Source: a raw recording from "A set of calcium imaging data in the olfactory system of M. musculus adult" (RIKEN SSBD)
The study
Two-photon GCaMP imaging of the olfactory system in living adult mice, from sensory neurons to mitral/tufted cells, comparing activity during nasal airflow (natural breathing, artificial sniffing or continuous flow) and during odors at several dilutions.

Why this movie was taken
It is one of a series of mixture recordings under periodic or continuous airflow. Here the odor is ethyl hexanoate + benzaldehyde (label 'EHXbz10000': 1:10000, proportions unknown) with periodic airflow, one artificial sniff per 0.6 s (inferred). The cells are mitral/tufted, probably dendrites in glomeruli (inferred); GCaMP variant not recorded. Both panels show the same 509 x 24 µm strip. Top: fluorescence (gray). Bottom: dF/F against the mean of 41-46 s, blurred 4 µm: black no change, red +30%, yellow +80%, white +150% or more, blue -25%, cyan -50%. 188 frames, 0.106 s apart, each the mean of 3 scans, cover 41.0-60.8 s of a 315 s recording. Odor times are not recorded; the first of six presentations is inferred to start at about 48 s (near frame 66). No motion or bleaching correction, so shifts can mimic signal changes. No printed clock.

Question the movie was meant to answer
Does fluorescence along the strip change with the sniff rhythm or around the inferred odor onset, and if so where, when and in which direction?

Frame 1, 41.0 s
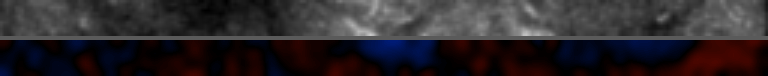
Mitral and tufted cells are the output neurons of the olfactory bulb, and this strip probably crosses their apical dendritic tufts within glomeruli. There, axons of sensory neurons sharing one odorant receptor release glutamate onto the tufts. Depolarisation lets calcium in, so GCaMP brightens; periglomerular and granule cell inhibition can pull it below resting level. Sensory neurons in other preparations also respond to airflow itself, partly through mechanosensitivity, so each 0.6 s artificial sniff could pace these cells before any odor arrives. The experiment asks how that airflow rhythm combines with a dilute ethyl hexanoate and benzaldehyde mixture, which may excite some glomeruli and suppress others.

At 41.0 s, about 7 s before the inferred odor, the cells appear to be at rest or ticking over with the airflow. Brighter neuropil with fine, process-like strands occupies the middle of the strip, beside a dim stretch that may be a gap between glomeruli or weakly labelled tissue. Deviations from baseline are small and mixed: a mid-strip patch sits modestly below its mean, while one end sits modestly above. These could be different sniff phases, spontaneous activity, noise or slight tissue movement; one frame cannot separate them.

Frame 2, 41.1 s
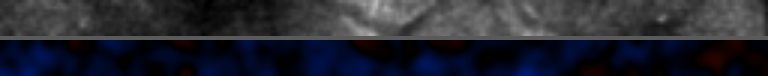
The tufts show no clear response yet. Within 0.1 s the modest mid-strip dip returns to about its baseline mean and the raised end loses most of its excess, while much of the strip settles slightly below its mean. Neither patch noted at 41.0 s persisted, which argues against steady suppression or excitation of particular glomeruli.

A slight, widespread dip could be the trough between airflow-driven inputs, when sensory axons release less glutamate and dendritic calcium is pumped out, but one step cannot show a 0.6 s rhythm. The falls are only about 3-7% in a step, which GCaMP can follow: the 6f variant, if that is the one used, decays in about 0.15 s in cortical neurons (PMC7378796). Noise remains possible in single patches. The tissue has moved sideways by well under 1 µm, so sliding explains little of it, although a small focus shift could. Recurrence at the sniff interval would favour a neural origin, though breathing or heartbeat could also be rhythmic.

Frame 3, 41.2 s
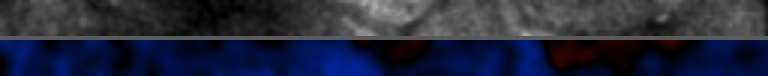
The tufts across most of the strip fall further below their baseline mean, so the slight dip at 41.1 s has lasted a second step and is less likely to be noise alone. A shared decline could be calcium clearing from the dendrites between airflow-driven inputs, with GCaMP fading after it. Broad inhibition is possible too, but no odor is expected yet and nothing here identifies it.

The dip is deepest, about 11%, in the tufts between the dim gap and the mid-strip processes, while the tufts well past those processes sit slightly above their mean, so glomeruli may be at different points of the same cycle. Sideways movement is a weak rival, because the processes are displaced by less than about 0.5 µm and the dip is smooth over tens of micrometres. A small shift in depth could still dim the strip. Recovery within the 0.6 s cycle would support airflow-locked activity.

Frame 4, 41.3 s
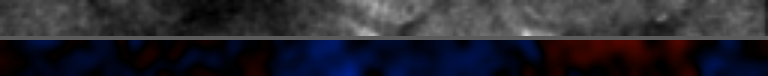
The tufts no longer change together. On the dim-gap side and out to that end of the strip they return close to their baseline mean, those around the bright mid-strip processes stay modestly below it, and the rise beyond them has lasted a second step and filled out to roughly 100 µm, across the strip's full width. That is the scale of a mouse glomerulus (median effective diameter about 78 µm, PMC12686850), so its mitral and tufted dendrites may share a calcium rise driven by airflow-evoked glutamate while their neighbours lag or receive inhibition. No odor is expected yet.

The processes have barely moved sideways, by less than about 0.2 µm, and a shifted bright process should leave a narrow rim, not a broad patch. A tilt in focus that brightens one region while dimming another is not excluded. The rise should fade and return about 0.6 s later if sniffs pace it, though a rhythmic movement could do the same.

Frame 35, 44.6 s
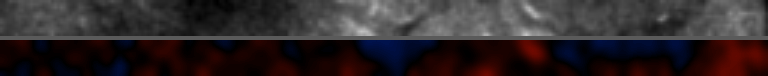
The tufts are paced by the airflow before any odor. Over these 3.3 s nearly the whole strip brightens and dims about every 0.6 s, the artificial-sniff interval, by roughly 9-15% from trough to peak in most regions. Sensory axons probably release a little glutamate with each airflow pulse, as airflow locking in mouse sensory and output neurons would predict (PMC7378796).

The glomeruli keep different phases. The roughly 100 µm patch peaks about 0.1 s before the tufts at the opposite end, while the upper mid-strip tufts run almost in antiphase. Thus at 44.3 s most of the strip is low with the patch still partly raised, then both ends peak and the patch dips by 44.6 s. The mid-strip dome next to the antiphase tufts also brightens for a few tenths of a second near 43.5 s, perhaps spontaneous activity in that glomerulus.

The tissue also shifts slightly with the rhythm, but by a few tenths of a micrometre, too little sideways to produce these changes. Other recordings of this series under continuous airflow lack the rhythm, so an independent breathing or heartbeat movement is unlikely; focus shifts caused by the airflow pulses remain possible.

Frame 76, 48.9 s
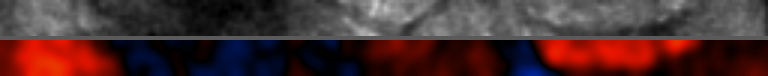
Two groups of mitral and tufted tufts are abruptly activated, probably the first odor response. Until 48.8 s the tufts kept their weak 0.6 s, airflow-paced rhythm, with one brief extra rise in the mid-strip dome near 46.5 s. By 48.9 s the tufts at the end beyond the dim gap, over about 80 µm, and those in the roughly 110 µm patch past the mid-strip processes have risen by about 30-45%, well beyond that rhythm. Each patch is glomerulus-sized, and the second now shows a curved border. Sensory axons responding to one or both odorants have probably released glutamate together, so calcium enters all the tufts sharing each glomerulus. An onset about 0.9 s after the inferred odor start could reflect delivery delay and the wait for an effective sniff.

The curved patch, which also led its neighbours in the resting rhythm, is among the first to respond. The dim gap and mid-strip stay near baseline, so movement does not explain the onset. The narrow dip beside the patch coincides with the low point of its resting rhythm, so odor-driven inhibition need not be invoked. Persistence is untested.

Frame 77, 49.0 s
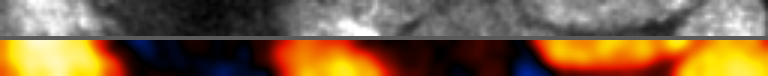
The odor response is spreading across glomeruli and strengthening within them. The tufts at the end beyond the dim gap have more than doubled in fluorescence, while those in the curved patch past the mid-strip processes have roughly doubled their rise, to about 60-70%. Two further groups join within this 0.1 s step: tufts between the dim gap and the mid-strip processes, which were at baseline, and those at the opposite end, which had barely begun to rise. Both now reach roughly 50-90%.

A dark seam separates the curved patch from the newly active end, as expected between neighbouring glomeruli. The staggered onsets probably reflect sensory axons whose receptors differ in sensitivity to the mixture, although local circuits could also delay some tufts. The dim gap and the mid-strip stretch between the active patches stay near baseline, so movement cannot plausibly explain rises this large and selective. The narrow dip persists, but still may be displacement.

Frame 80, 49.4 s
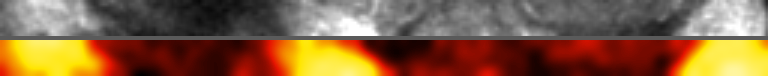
The glomeruli now separate by time course. The tufts in the curved patch have a brief response: they fade steadily from about 70% above baseline to about 20% within 0.4 s, no higher than their surroundings. The two groups that joined last climb to roughly 100-150% over the next 0.1-0.3 s, and the far-end group beyond the dim gap peaks near 49.2 s. All three then ease slightly but stay strongly raised.

The patch's outline holds while it begins to dim, so falling calcium probably contributes, although its texture later changes and a focus shift may add to the loss. Its sensory input may have been brief, or periglomerular inhibition may have cut it short, while stronger input sustains its neighbours.

A weak rise of 10-20% now covers the dim gap and mid-strip, possibly a new sniff, scattered light or movement. The narrow dip has gone, which argues against lasting inhibition there. Less than one 0.6 s cycle has passed since onset, so sniff-locking remains untested.

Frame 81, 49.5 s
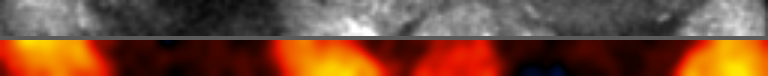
A further group of mid-strip tufts brightens while the strongly responding glomeruli fade. The tufts just past the sustained group beside the dim gap rise from about 15% to 30-40% above baseline within 0.1 s, filling a dome roughly 60 µm wide with a dark rim, like part of a glomerulus. The same dome had shown weaker, brief rises near 43.5 and 46.5 s, so it is probably a glomerulus with its own ongoing activity. A rise at this same moment occurs in repeat recordings of the series, which favours a delayed odor response, from later sensory input or release from inhibition, over a chance focus shift.

The three sustained groups lose about a third of their rise in 0.1 s, and the curved patch is nearly back to baseline, as if calcium is being cleared between inputs. The weak rise in the dim gap also fades, and part of the stretch toward the opposite end dips slightly below baseline; this fits the falling part of the airflow-paced cycle and does not establish inhibition.

Only about 0.5 s has passed since the first rise, slightly less than one sniff cycle, so a second sniff-locked activation cannot yet be judged.

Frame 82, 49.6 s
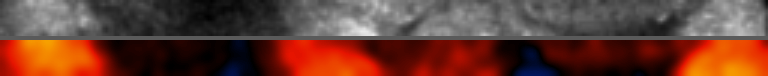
The strongly responding glomeruli keep losing calcium signal, while the late dome proves transient. The tufts at both ends of the strip ease from roughly 75-85% to 60-65% above baseline, and those beside the dim gap fall further, to about 40-45%. A second consecutive decline with their borders intact fits pumps clearing dendritic calcium faster than sensory input replaces it. The unequal falls may reflect different input strength or local inhibition.

The dome drops from 30-40% to about 15-20% within 0.1 s. A fall this quick is within reach of a fast GCaMP after a brief input, and the dome keeps its place, so a short, late activation of that glomerulus fits better than movement.

Beyond it, a narrow dip lies on the bright processes, while the curved patch stops falling and stands about 10% above baseline, like a small upturn. The dim gap is back near its baseline, so the excitation remains confined to particular glomeruli. The three sustained groups do not yet rise together in a second response.

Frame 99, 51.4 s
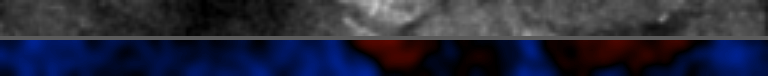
The odor-activated glomeruli fire a second time and then fall back to rest. At 49.7 s the two end groups jump again to more than 100% above baseline, those beside the dim gap climb to about 75% by 49.8 s, and the curved patch, which had nearly recovered, returns to about 50%. The second peaks follow the first by about 0.55-0.65 s, close to one sniff, and the patch again leads slightly. A second odor-laden airflow pulse probably drove renewed glutamate release. A similar pair of pulses, 0.65-0.75 s apart, also occurs in recordings under continuous airflow, so pulsed odor delivery could contribute.

The second response is weaker in most groups, clearly so beside the gap, perhaps through adaptation, presynaptic inhibition or fading odor. By about 50.3-50.4 s pumps have cleared most of the calcium. The tufts beyond the dim gap and beside it then average about 7-8% below baseline to 51.4 s, while the curved patch drifts slightly above it. The dip beyond the gap recurs in repeat recordings, clearly in most, so after-inhibition or reduced tonic input is plausible. The 0.6 s airflow rhythm is visible again on top of it.

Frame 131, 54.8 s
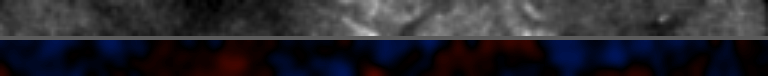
The mitral and tufted tufts stay without a second odor response and return to their airflow-paced rhythm. Nearly all regions again rise and fall by roughly 10% every 0.6 s, with the same order as before the odor: the curved patch leads and the upper mid-strip runs nearly in antiphase to its neighbours. Calcium clearance from the odor response therefore looks complete, and the sniff-paced input looks unchanged in timing.

The mean levels differ between glomeruli. The tufts beyond the dim gap recover from their after-dip by about 53 s, which fits a short-lived after-inhibition or loss of input. The slight excess in the curved patch also disappears. The tufts beside the gap and at the opposite end, however, keep cycling about a mean roughly 6% below their earlier baseline. The opposite end had begun to decline before the odor, and the tissue has crept sideways by about 0.5 µm, so slow drift may account for part of this. At 54.4 s most of the strip is at the low point of its cycle, and it recovers over the next 0.2-0.3 s.

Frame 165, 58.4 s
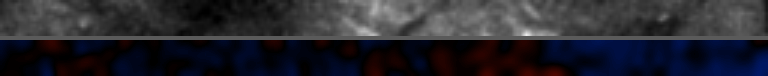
The mitral and tufted tufts keep their airflow-paced rhythm with no new odor response about 9 s after the first. None of the formerly active glomeruli shows a delayed odor-sized rise, so their dendritic calcium stays cleared. The tufts beside the dim gap and at the opposite end still cycle about a mean roughly 6% below their pre-odor level. Lasting inhibition, reduced tonic input or slow focus drift could each cause that.

Fluctuations continue about every 0.6 s, as expected if each artificial sniff still releases a little glutamate. At 58.1-58.4 s the tufts on the dim-gap side swing from a trough to a peak and back, one such cycle. The upper mid-strip tufts do the opposite. The strongest rise, about 25-30% at 58.3 s, is a narrow band on a bright process past the mid-strip, which also brightens once per cycle; a small movement of this thin process may enlarge its signal. The mid-strip dome also brightens briefly near 55.5 s, about 20% in places, resembling its earlier brief rises.

The constant rhythm shows that the odor response did not lastingly disrupt the airflow drive.

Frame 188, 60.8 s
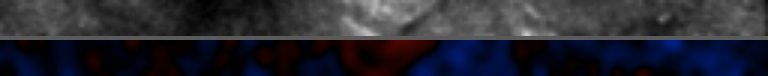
The mitral and tufted tufts end this excerpt in their airflow-paced resting state, about 11 s after the start of their only odor response here, with no second response. Over the last 0.5 s they pass through one more cycle: most of the strip is low near 60.3-60.4 s, both ends and the dim-gap side rise by 60.6-60.7 s, and the rise is fading by 60.8 s. The curved patch peaks about 0.1 s before the ends, and the upper mid-strip tufts fall as the others rise and recover as they fade. This is the order seen before the odor.

The dim gap takes part weakly, perhaps through light from tufts above or below it, which is why the change seems to cross glomerular borders. Small movement through focus may add to the signal on the thin mid-strip processes, but phase differences that follow glomerular borders favour calcium.

The tufts beside the gap still cycle about a mean some 5% below their pre-odor level. Their transient excitation has otherwise been cleared, and airflow again appears to be the main rhythmic drive.

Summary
Sensory axons release glutamate onto mitral and tufted dendrites, and GCaMP reports the resulting calcium entry. From 41.0 to 48.8 s the tufts followed the airflow: most regions rose and fell by about 9-15% every 0.60 s, with the curved patch leading by about 0.1 s and the upper mid-strip almost in antiphase. At 48.9 s the tufts beyond the dim gap and in the curved patch past the mid-strip brightened abruptly. Tufts beside the gap and at the opposite end joined at 49.0 s. The three strong groups peaked at 115-135% near 49.2 s, the patch at about 65% near 49.1 s, and a mid-strip dome rose late, at 49.5 s. All four main groups fell to a trough near 49.5-49.6 s and responded again at 49.7-49.8 s: the two ends to about 115%, beside the gap about 75%, the patch about 50%.

Clearance by calcium pumps, once input fell, probably ended the response by about 50.3-50.4 s. The tufts beyond the gap then dipped about 6% until about 52-53 s. The 0.6 s rhythm continued to 60.8 s.

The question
Yes, to both parts. Before and after the odor, fluorescence follows a 0.60 s rhythm over nearly the whole strip, carrying most of the fluctuation in most regions. Two continuous-airflow recordings of the series lack it, and the other periodic recording has it with the same order of phases. This fits airflow locking of sensory and output neurons known in other mice (PMC7378796). The tissue also moves with the airflow, but only by a few tenths of a micrometre; sideways movement predicts a small part of the change. The early-phase region largely coincides with the curved patch, and the antiphase border follows the edge of the group beside the gap, as calcium in separate glomeruli would. Focus shifts remain an untested contributor, because there is no sniff trace or calcium-insensitive marker.

Around the inferred odor onset, selective increases began at 48.9-49.0 s and came in two pulses about 0.6 s apart. They fit two sniffs, but continuous-airflow recordings show a similar pair 0.65-0.75 s apart, so pulsed odor delivery is a rival. The excerpt holds one presentation.

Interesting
1. The curved patch peaked first both at rest and in the odor pulses, by about 0.1 s, and the mid-strip dome peaked about 0.25 s after the strong groups. A glomerulus may keep its place in the sniff cycle when odor is added. I am fairly sure of the order and unsure whether sensory input or local inhibition sets it. Imaging sensory axons with a sniff trace would test it.

2. The group beside the gap responded to the second pulse at about two thirds of its first peak, while the far end nearly repeated its first. Adaptation, presynaptic inhibition or fading odor could differ between glomeruli. I am sure of the difference and unsure of the cause. Longer odor trials with GABA-B receptors blocked would help.

3. The far-end dip after the odor recurs in repeat recordings, clearly in most, so a brief after-inhibition or loss of tonic input is plausible. By contrast, tufts beside the gap and at the opposite end stayed about 6% low for 10 s. The opposite end was already declining before the odor, the tissue crept by about 0.5 µm, and the continuous-airflow recordings show no lasting offset as large. My confidence in a neural cause for the lasting offset is low; motion-corrected, odor-free trials would test it.

